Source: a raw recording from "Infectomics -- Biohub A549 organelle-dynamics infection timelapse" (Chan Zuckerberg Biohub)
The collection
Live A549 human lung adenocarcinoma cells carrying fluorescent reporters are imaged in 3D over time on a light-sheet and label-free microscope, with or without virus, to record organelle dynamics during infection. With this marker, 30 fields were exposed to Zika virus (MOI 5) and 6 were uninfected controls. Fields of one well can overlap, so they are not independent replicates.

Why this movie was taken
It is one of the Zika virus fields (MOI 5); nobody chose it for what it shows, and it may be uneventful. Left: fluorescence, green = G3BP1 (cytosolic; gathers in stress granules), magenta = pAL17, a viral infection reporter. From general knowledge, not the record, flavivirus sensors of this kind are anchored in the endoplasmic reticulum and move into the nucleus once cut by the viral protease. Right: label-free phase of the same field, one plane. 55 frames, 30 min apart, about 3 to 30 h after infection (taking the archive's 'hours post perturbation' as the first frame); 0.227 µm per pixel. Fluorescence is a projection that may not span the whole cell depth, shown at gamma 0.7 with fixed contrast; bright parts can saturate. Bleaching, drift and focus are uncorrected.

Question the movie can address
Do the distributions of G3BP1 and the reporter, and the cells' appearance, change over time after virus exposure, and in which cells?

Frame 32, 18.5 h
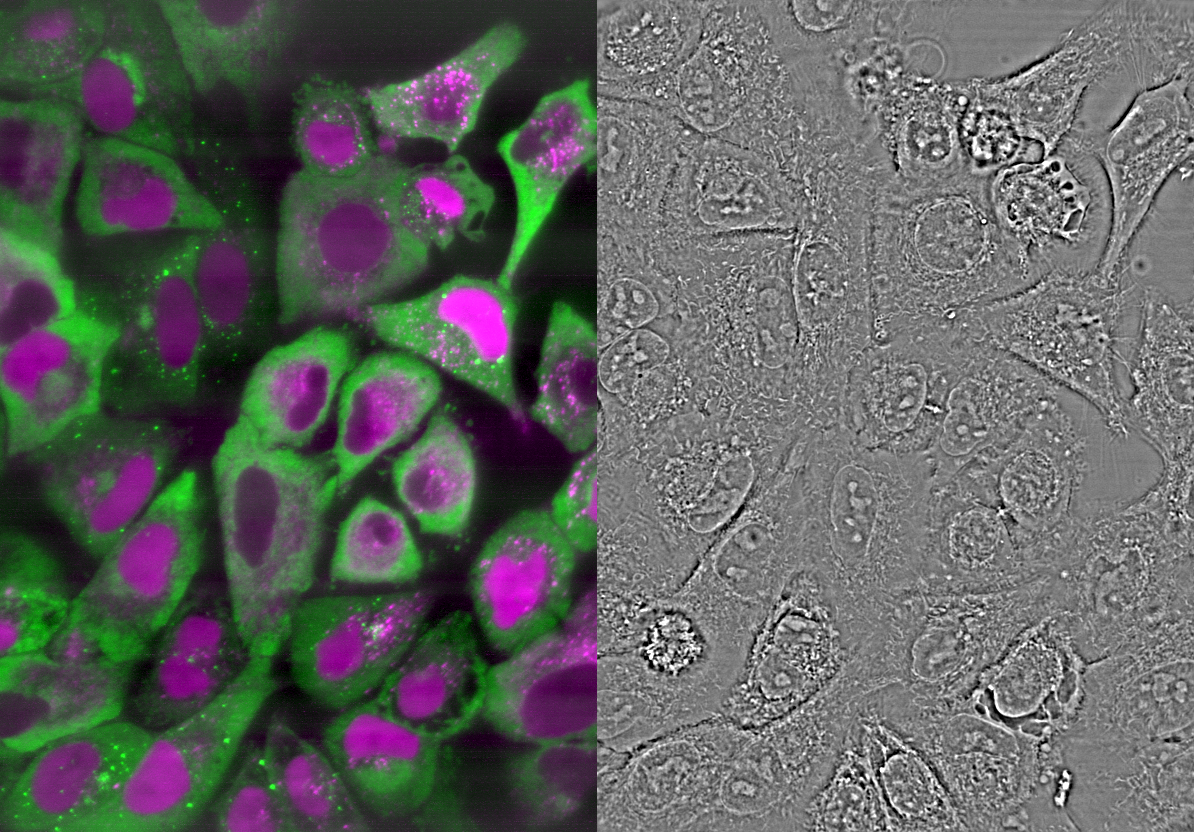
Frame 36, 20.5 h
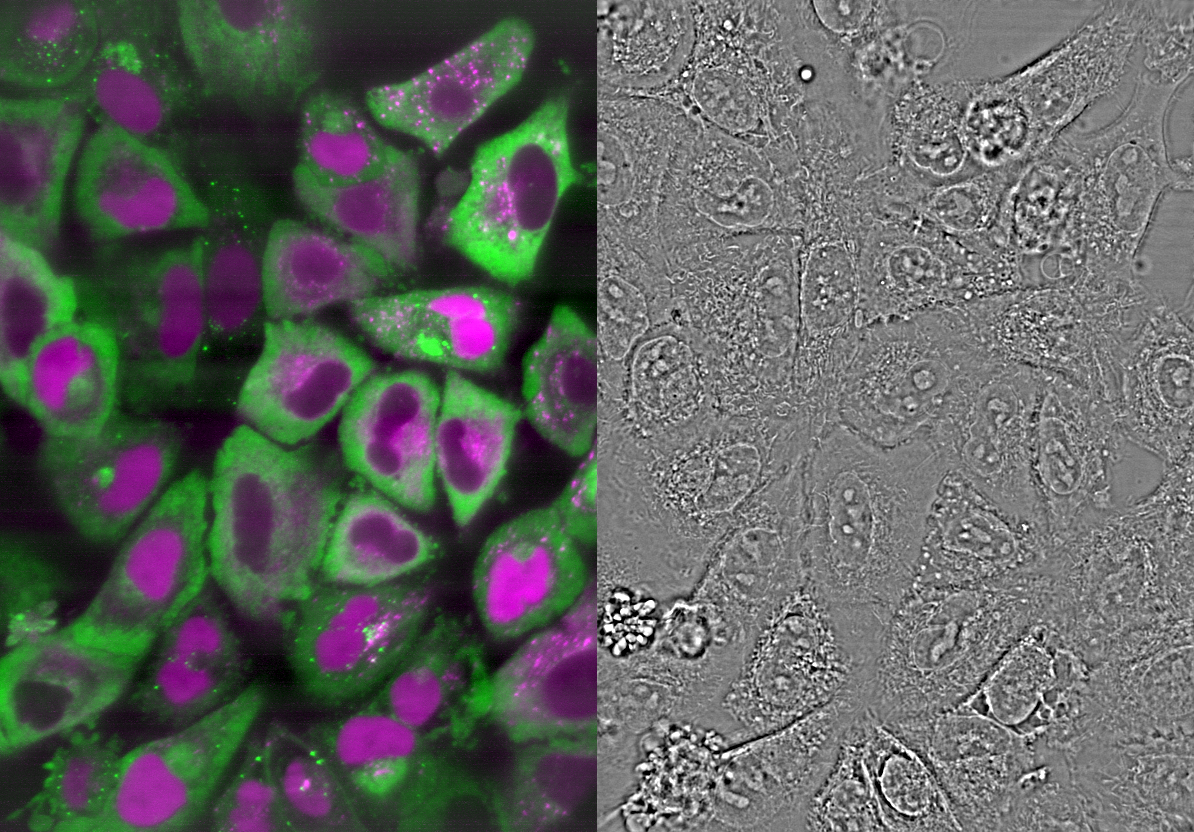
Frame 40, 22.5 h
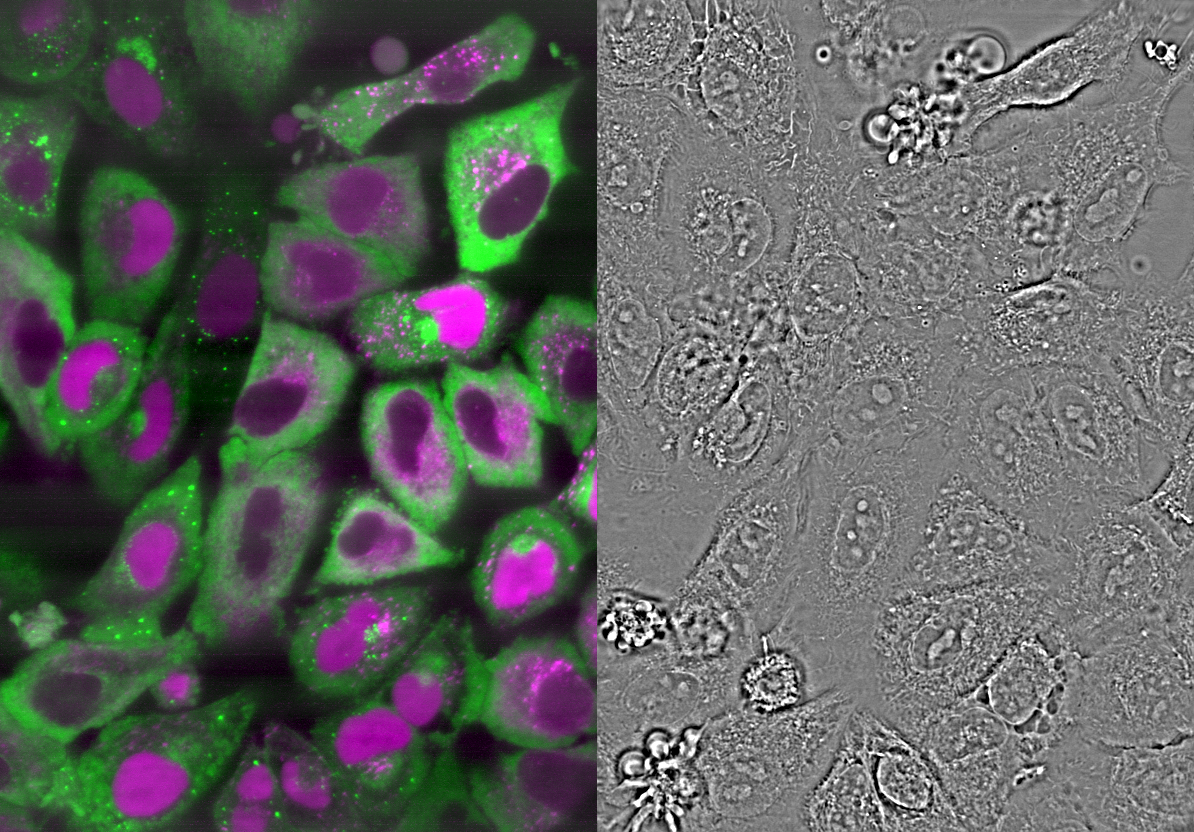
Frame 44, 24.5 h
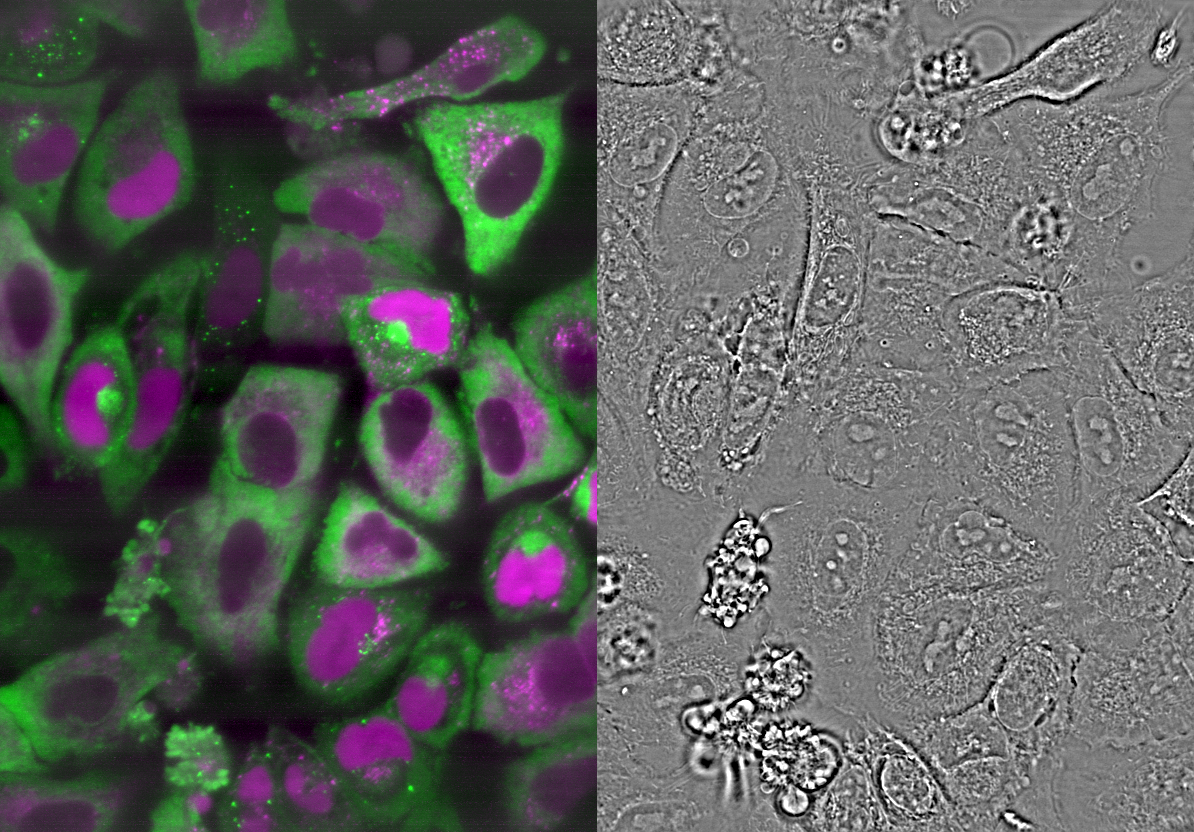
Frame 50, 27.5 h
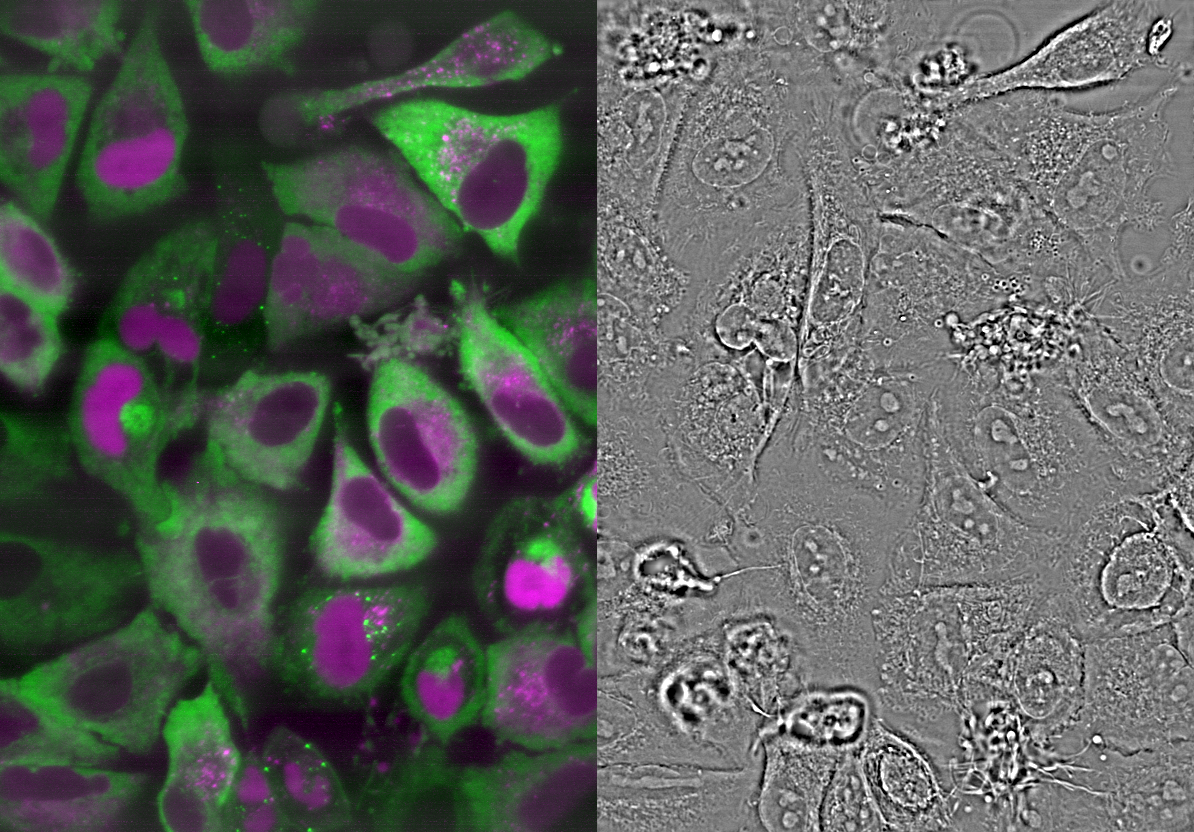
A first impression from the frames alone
The nucleus becomes notched before G3BP1 fills the notch. Seen: by 18.5-19.0 h the loaded nucleus has a clear notch with pAL17 puncta around it but no strong G3BP1 clump. A G3BP1 body becomes obvious there only at about 20.5-22 h, then sharpens to 30 h. If this order is real, something else indents the nucleus first and G3BP1 arrives later. That argues against an ordinary stress granule pressing on the nucleus. Inference: a perinuclear viral membrane compartment, or a centrosomal organelle cluster, forms first and later recruits G3BP1. Other work places G3BP1 with Zika dsRNA (PMC6613768) and shows replication compartments gathering beside the nucleus (PMC10754076). The order 'notch, then recruitment' would be a testable addition.

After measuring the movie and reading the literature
Nucleus dented before G3BP1 filled the dent
In one Zika-exposed cell the nucleus was clearly dented about five hours before the stress-granule protein G3BP1 built up in the dent, but only 3 of 7 hand-picked cells showed G3BP1 going from scarce to plentiful there, and uninfected cells have dented nuclei too.

What could not be tested comes first: there are no z-stacks and no viral, ER or centrosome markers, and lags were not measured in an unselected set of cells. The controls do not support a virus-specific dent.

In the named cell (1 of 1) the first reader's order holds. A concavity appears by about 11-12.5 h and is unmistakable by 15.5 h. From 15.5 to 19 h it is about 1.6-2.7 µm deep while G3BP1 inside is only about 0.5-0.7 of the surrounding cytoplasm. G3BP1 passes cytoplasm level at 20.5 h, reaches twice it at 22.5 h and three times at 24 h, without a sustained deepening of the dent. Later ratios are exaggerated by cytoplasmic loss. Ratios before 15.5 h were discarded because the mask was wrong. Brightness, focus and saturation are steady, but the projection may omit depth, so a body above or below the projected slab at 15-19 h is not excluded.

I followed 7 hand-picked cells. Three (A, B and, in well B6, E) went from G3BP1-poor to G3BP1-rich beside the nucleus. Even here there is a conflict: in B the dent deepens from 1.1 to 3.3 µm between 22 and 26.5 h, together with G3BP1. Of the other four, cell D shows the body before the bend, C brightens with little earlier change in shape, one B6 cell shows pocket and G3BP1 together by about 11-12.5 h, and the brightest main-field cell is already curved when granules coalesce beside it at 20 h, with no poor phase measured. So the order is not a rule.

Uninfected A549 nuclei are often lobed, with pAL17-rich cytoplasm in the cleft: 51/108 and 35/54 nuclei late, against 29/65, 25/40, 7/20 and 18/41 in Zika fields. Cell E was lobed at 7.5 h. No compact G3BP1 body was seen by eye in control frames, but an automatic score did not separate conditions beyond the main field.

The literature makes a viral reading plausible: a juxtanuclear viroplasm with a bean-shaped nucleus (PMC8699624), live ER convergence (PMC10754076) and G3BP1 with dsRNA (PMC6613768). The best account is that an organelle pocket, normal or virus-remodelled, holds the dent first and G3BP1 enters later. Seen: the order and early depletion in a few cells. Untested: what the pocket is, what makes the dent, and why G3BP1 enters. Left as new is live timing in 3 of 7 selected cells; unselected, full-depth lag measurements in nuclei that start round would decide.

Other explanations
1. Ordinary A549 nuclear lobing around centrosome/Golgi, with G3BP1 arriving later. For: controls are full of notched nuclei with pAL17-rich cytoplasm in the cleft; late notched counts were 51/108 and 35/54 in controls versus 29/65, 25/40, 7/20 and 18/41 in Zika fields. As the origin of the dent about 0.5; compatible with the explanation above.
2. A G3BP1 body presses the nucleus in. Against in cell A: the dent is at its usual depth while G3BP1 is below cytoplasm level. For elsewhere: in B the dent grows with G3BP1; in D the body is seen at about 16.5-17.5 h beside a nearly flat nucleus that bends by 19.5-22.5 h. About 0.05 for A; open, perhaps 0.3, for B and D.
3. Body out of the projected depth in A at 15-19 h. The projection may not span the cell, so this cannot be excluded; a smooth rise and an outline in place throughout speak against it. About 0.2.
4. G3BP1 left behind as cytoplasm is lost. Explains part of the late ratio, not the 4.5-fold raw rise by 24 h. About 0.1.

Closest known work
Nearest: PMC8699624 (opened, passages): Zika viroplasm in fixed SNB19 cells, mature in 23% at 12 h and 79% at 24 h, usually toroidal, centrosome-associated, dsRNA near the core, nucleus 'typically distorted into a concave bean-like shape'. Same: juxtanuclear body, dented nucleus, time scale. Differs: no G3BP1 in the passages read, not followed live per cell.
PMC6613768 (opened): in Huh7 fixed at 1 day, G3BP1 strongly colocalises with dsRNA and co-fractionates with replication complexes. Differs: no time course or nuclear shape.
PMC10754076 (opened, passages): live ER clusters converge into perinuclear main compartments around 20 h and after; no G3BP1 or notch in the passages read.
PMC13517270 (opened, passages): NS3 alone builds a similar ER-recruiting compartment beside the nucleus.
PMC10830107 (opened, passages): G3BP1-dependent viral RNA condensation goes with disrupted replication organelles; G3BP1 excluded from the SARS-CoV-2 organelle.
PMC12282152 (abstract only): G3BP1 recruited to arterivirus replication sites without stress granules.
Left as new: live order and the G3BP1-poor-to-rich change, in 3 of 7 cells.

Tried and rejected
Automatic dent counting: fraction over 1.5 µm 0.11-0.85 in infected and 0.38-0.68 in control fields, so no infection effect; some masks are gaps. Automatic notch enrichment: late ratio above 1.5 in 11/29, 2/25, 0/7 and 2/18 notched nuclei of the four Zika fields, and 3/51 and 8/35 in controls; above 2 in 9/29, 0/25, 0/7, 1/18 versus 1/51, 1/35. It does not separate the conditions outside the main field, so it counts against generality. It reads contrast with neighbours as enrichment in some cases (inference) and was not validated cell by cell. Sector measurement of cells B-E: masks leak into pAL17-rich cytoplasm in early B and D, E masks failed, and the printout was cut during D; E was redone with discs, D is by eye. One script crashed. Phase shows a pale smooth area at the notch from about 15.5 h, not decisive.

